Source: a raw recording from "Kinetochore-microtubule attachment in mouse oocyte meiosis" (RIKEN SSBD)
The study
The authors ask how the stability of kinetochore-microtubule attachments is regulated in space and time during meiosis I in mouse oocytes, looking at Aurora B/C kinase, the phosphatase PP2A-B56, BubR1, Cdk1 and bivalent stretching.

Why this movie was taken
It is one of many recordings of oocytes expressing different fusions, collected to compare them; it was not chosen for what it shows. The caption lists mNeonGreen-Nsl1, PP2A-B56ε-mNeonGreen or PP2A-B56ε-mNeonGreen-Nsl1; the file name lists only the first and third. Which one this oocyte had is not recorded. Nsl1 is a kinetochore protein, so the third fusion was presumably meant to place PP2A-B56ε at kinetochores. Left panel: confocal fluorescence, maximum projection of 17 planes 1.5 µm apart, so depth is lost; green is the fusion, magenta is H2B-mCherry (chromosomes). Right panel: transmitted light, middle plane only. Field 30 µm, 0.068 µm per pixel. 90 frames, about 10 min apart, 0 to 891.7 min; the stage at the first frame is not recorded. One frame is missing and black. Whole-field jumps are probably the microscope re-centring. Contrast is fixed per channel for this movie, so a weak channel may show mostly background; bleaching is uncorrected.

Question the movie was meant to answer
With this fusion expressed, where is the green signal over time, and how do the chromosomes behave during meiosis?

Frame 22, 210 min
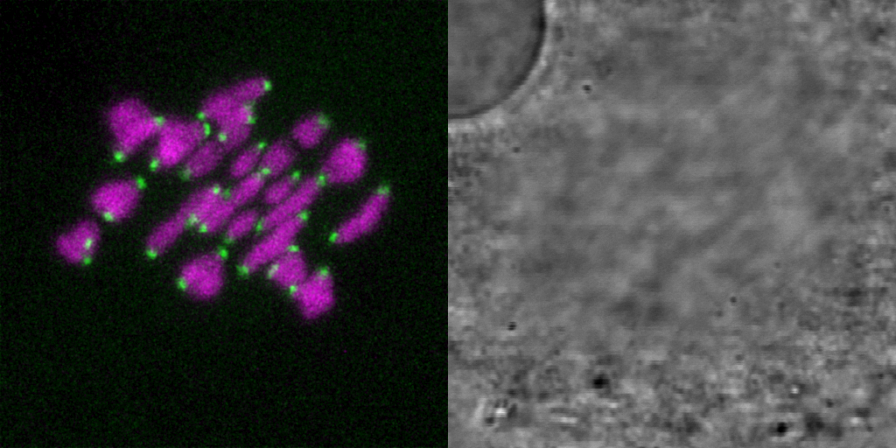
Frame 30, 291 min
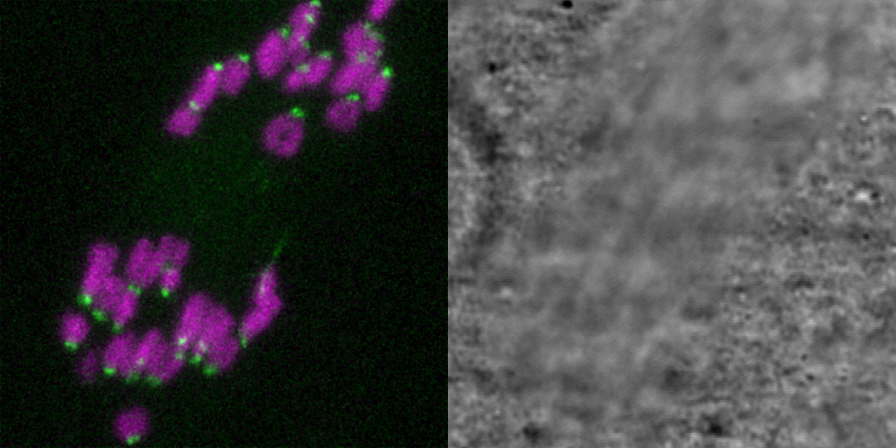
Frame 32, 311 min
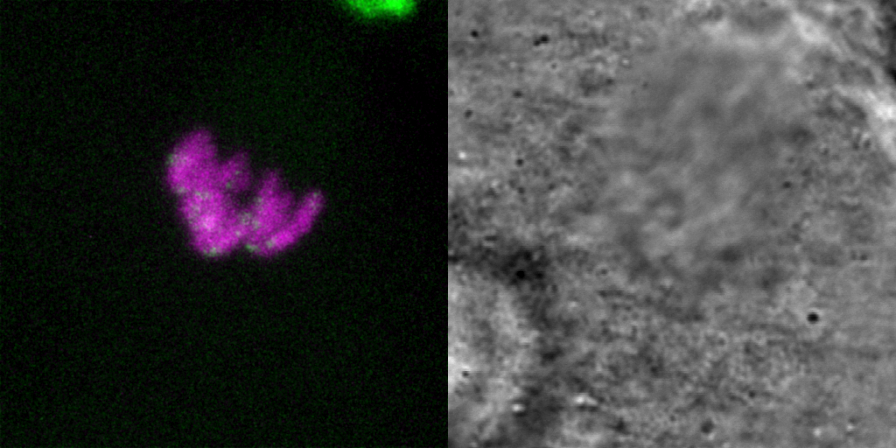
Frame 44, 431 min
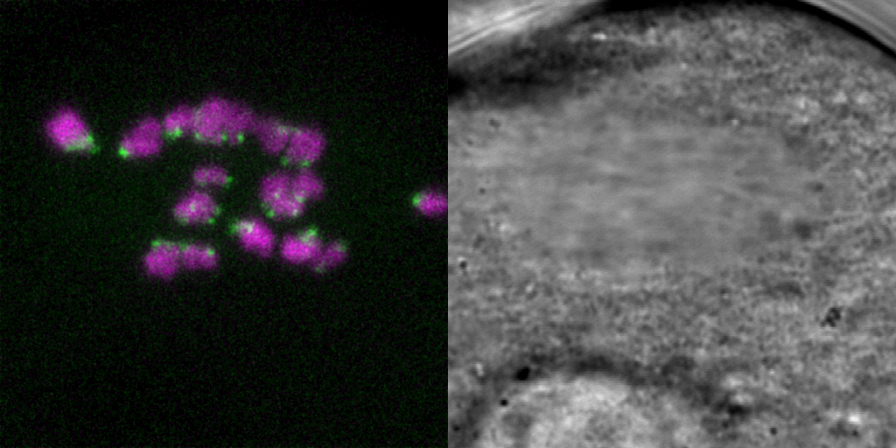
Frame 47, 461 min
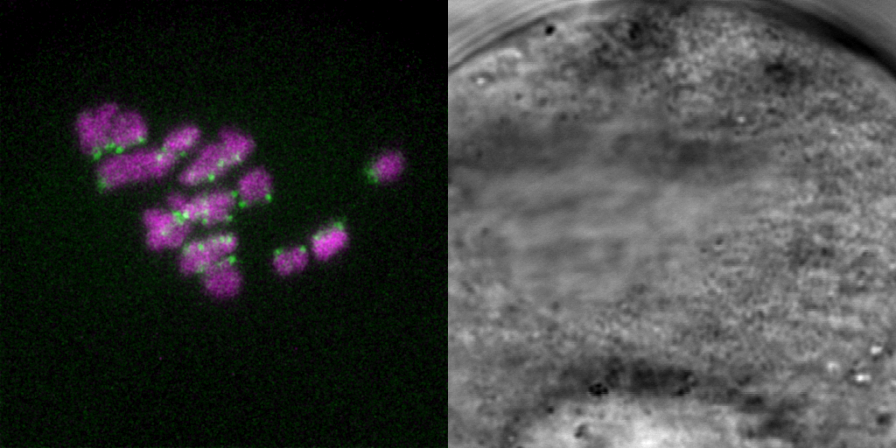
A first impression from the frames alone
The fusion leaves kinetochores while a much brighter pool builds at the midzone and persists at the midbody. Seen: faint midzone signal at 291 min, bright patches at 301 min, then a dense bar still visible at 401 min. Kinetochore dots fade strongly over 291 to 351 min. Established: PP2A-B56 is reported at the central spindle in other cells, and Prc1 binds both kinetochores and the oocyte midzone. Inference: kinetochore material or the fusion may be handed over to antiparallel microtubules, or a cytoplasmic pool binds there independently. Other oocytes of the set show it too, so it is reproducible but does not identify the fusion.

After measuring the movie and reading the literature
Kinetochore-labelled fusion protein also gathers at division midzone
In four of four mouse egg cells filmed, a green-tagged protein that had marked the chromosomes' attachment sites faded there as the chromosomes separated and then gathered midway between them, but these movies cannot show whether it moved across or came from the surrounding cytoplasm.

What cannot be tested comes first: the fusion is unrecorded, there is no free-tag control, and nothing was photoconverted, so the source and the binding partner are inferences. One test also went against my first reading, given below.

When homologous chromosomes part at anaphase I, overlapping microtubules fill the space between them and are later squeezed into the midbody beside the polar body. In 4 of 4 oocytes the green fusion fades at kinetochores and gathers there. In the main movie there is haze at 291 min (14.2 against about 5), bundle-like patches at 301 min and a bar still present at 401 min. Median kinetochore signal falls from 6,613 to 1,784 at 301 min, then recovers to about half, so bleaching alone is not the cause. The bar holds almost no red. Its gaps at frames 33-35 and 38 are the bar leaving the field.

Is it handover? Comparing midzone with pre-anaphase signal within a movie cancels display gain. Against bright kinetochore spots, the midzone is in excess in 3 of 4 oocytes and near equal in the main one. Against all chromosome-associated green it is smaller in 3 of 4, and larger only in L18 and only from frame 29. The first measure is too strict and the second too generous. Bulk handover is therefore not excluded in three oocytes. L18, with weak kinetochores and a strong midzone, shows that the sites do not scale together, but new protein could explain its late rise. At 5-min sampling (one movie) kinetochores dim at frame 74, patches are visible at 75-76, and the automatic count clearly rises at 77. I favour a soluble pool, about 0.6.

Could the data processing produce this? Maximum projection stacks depth and could make a line of signal look like one structure, but not create a red-free patch absent before anaphase. It, saturation, gamma and field cropping do affect the ratios, probably lowering the thick midzone more than point-like kinetochores, and clumping can hide kinetochores. The ratios are approximate.

The nearest paper opened, PMC7253481, shows Prc1 at kinetochores and then the anaphase I midzone in mouse oocytes, with Ndc80/Nuf2 binding Prc1. KIF4A-PP2A-B56 acts at the central spindle elsewhere. What is left as new is the pattern for an Nsl1 and/or B56 fusion. The source text and Figure S5E were not readable; the record and abstract do not mention it. I score it as a reproducible new case of a known kind. Recorded single fusions beside free mNeonGreen would show which part matters, and photoconversion would show the source.

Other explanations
Source:
1. Direct kinetochore-to-midzone handover as main source: about 0.2. For: chromosome-associated green is large enough in 3 of 4 oocytes; near-simultaneous change; one fibre in one frame, which could equally be a stretched kinetochore or labelled microtubules. Against: L18, 1 of 4, exceeds all chromosome green at later frames; spot measure exceeds in 3 of 4.
2. New synthesis feeding the midzone: unquantified, may contribute, especially to L18's late rise. Kinetochore and cytoplasmic green were also rising in L18 before anaphase.
Partner (a separate question):
3. Through B56, e.g. KIF4A: about 0.5. For: known B56 behaviour. Against: fusion unrecorded.
4. Through Nsl1, e.g. Ndc80-Prc1 or Mis12-microtubule contacts: about 0.3. For: Ndc80/Nuf2 binds Prc1 in oocytes; MIS12 reported to bind beta-tubulin (abstract). Against: no paper found; overexpression may force it.
5. Passive trapping of the tag or aggregates: about 0.1. Against: bundle-like patches precede the bar. Untested without free tag.
6. Bleed-through, autofluorescence or display artefact: below 0.05. Main bar has almost no red; no uninjected control.

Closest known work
NEAREST OPENED: PMC7253481 (passages opened): Prc1 at mouse-oocyte kinetochores, then at the anaphase I midzone, with Ndc80/Nuf2 binding Prc1. Same cell, stage and places. Left as new: the same pattern for an Nsl1 and/or B56 fusion, identity unresolved.
PMC7108865 (passages opened): cites Bastos et al. 2014 for KIF4A-PP2A-B56 at the anaphase central spindle. Same phosphatase and place, other cells. Bastos 2014 not opened.
PMC10979585 (abstract only): KIFC3 moves from centromeres to midbody in mouse oocytes; different protein.
PMC6679583 (abstract only): BUB-1 and CLS-2 in the C. elegans oocyte central spindle; different species and proteins.
PMC13336412 (passages opened): MIS12 in mouse oocytes; my keyword search returned no midzone or midbody passage.
PMC7072534 (passages opened): review of PP2A-B56 in oocyte MI; no midzone pool in passages returned.

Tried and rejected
My earlier claim that kinetochores could not be the sole source in 3 of 4 oocytes: withdrawn after the generous budget; it survives only for L18 at later frames. Red bleed-through into the main bar: rejected, though residual green on clumped chromosomes after anaphase correlates with red (0.2-0.9), so some chromosome green is probably bleed-through. Bleaching as sole cause of kinetochore loss: rejected, signal recovers. Main midbody 'absence' at 33-35 and 38: field movement. Automatic sums that picked chromosomes or background (a check main frames 33-38; a check pre-anaphase): discarded. L21 frame 26 overlaps chromosomes, so its peak is less secure than frames 23-24. L18 frames 28 and 30 drop sharply (28,000 and 93,000), probably position or depth; not explained. Cytoplasmic depletion: confounded by oocyte edge and re-centring; not used. Identifying the fusion from its pattern: not secure. Tenth search refused.

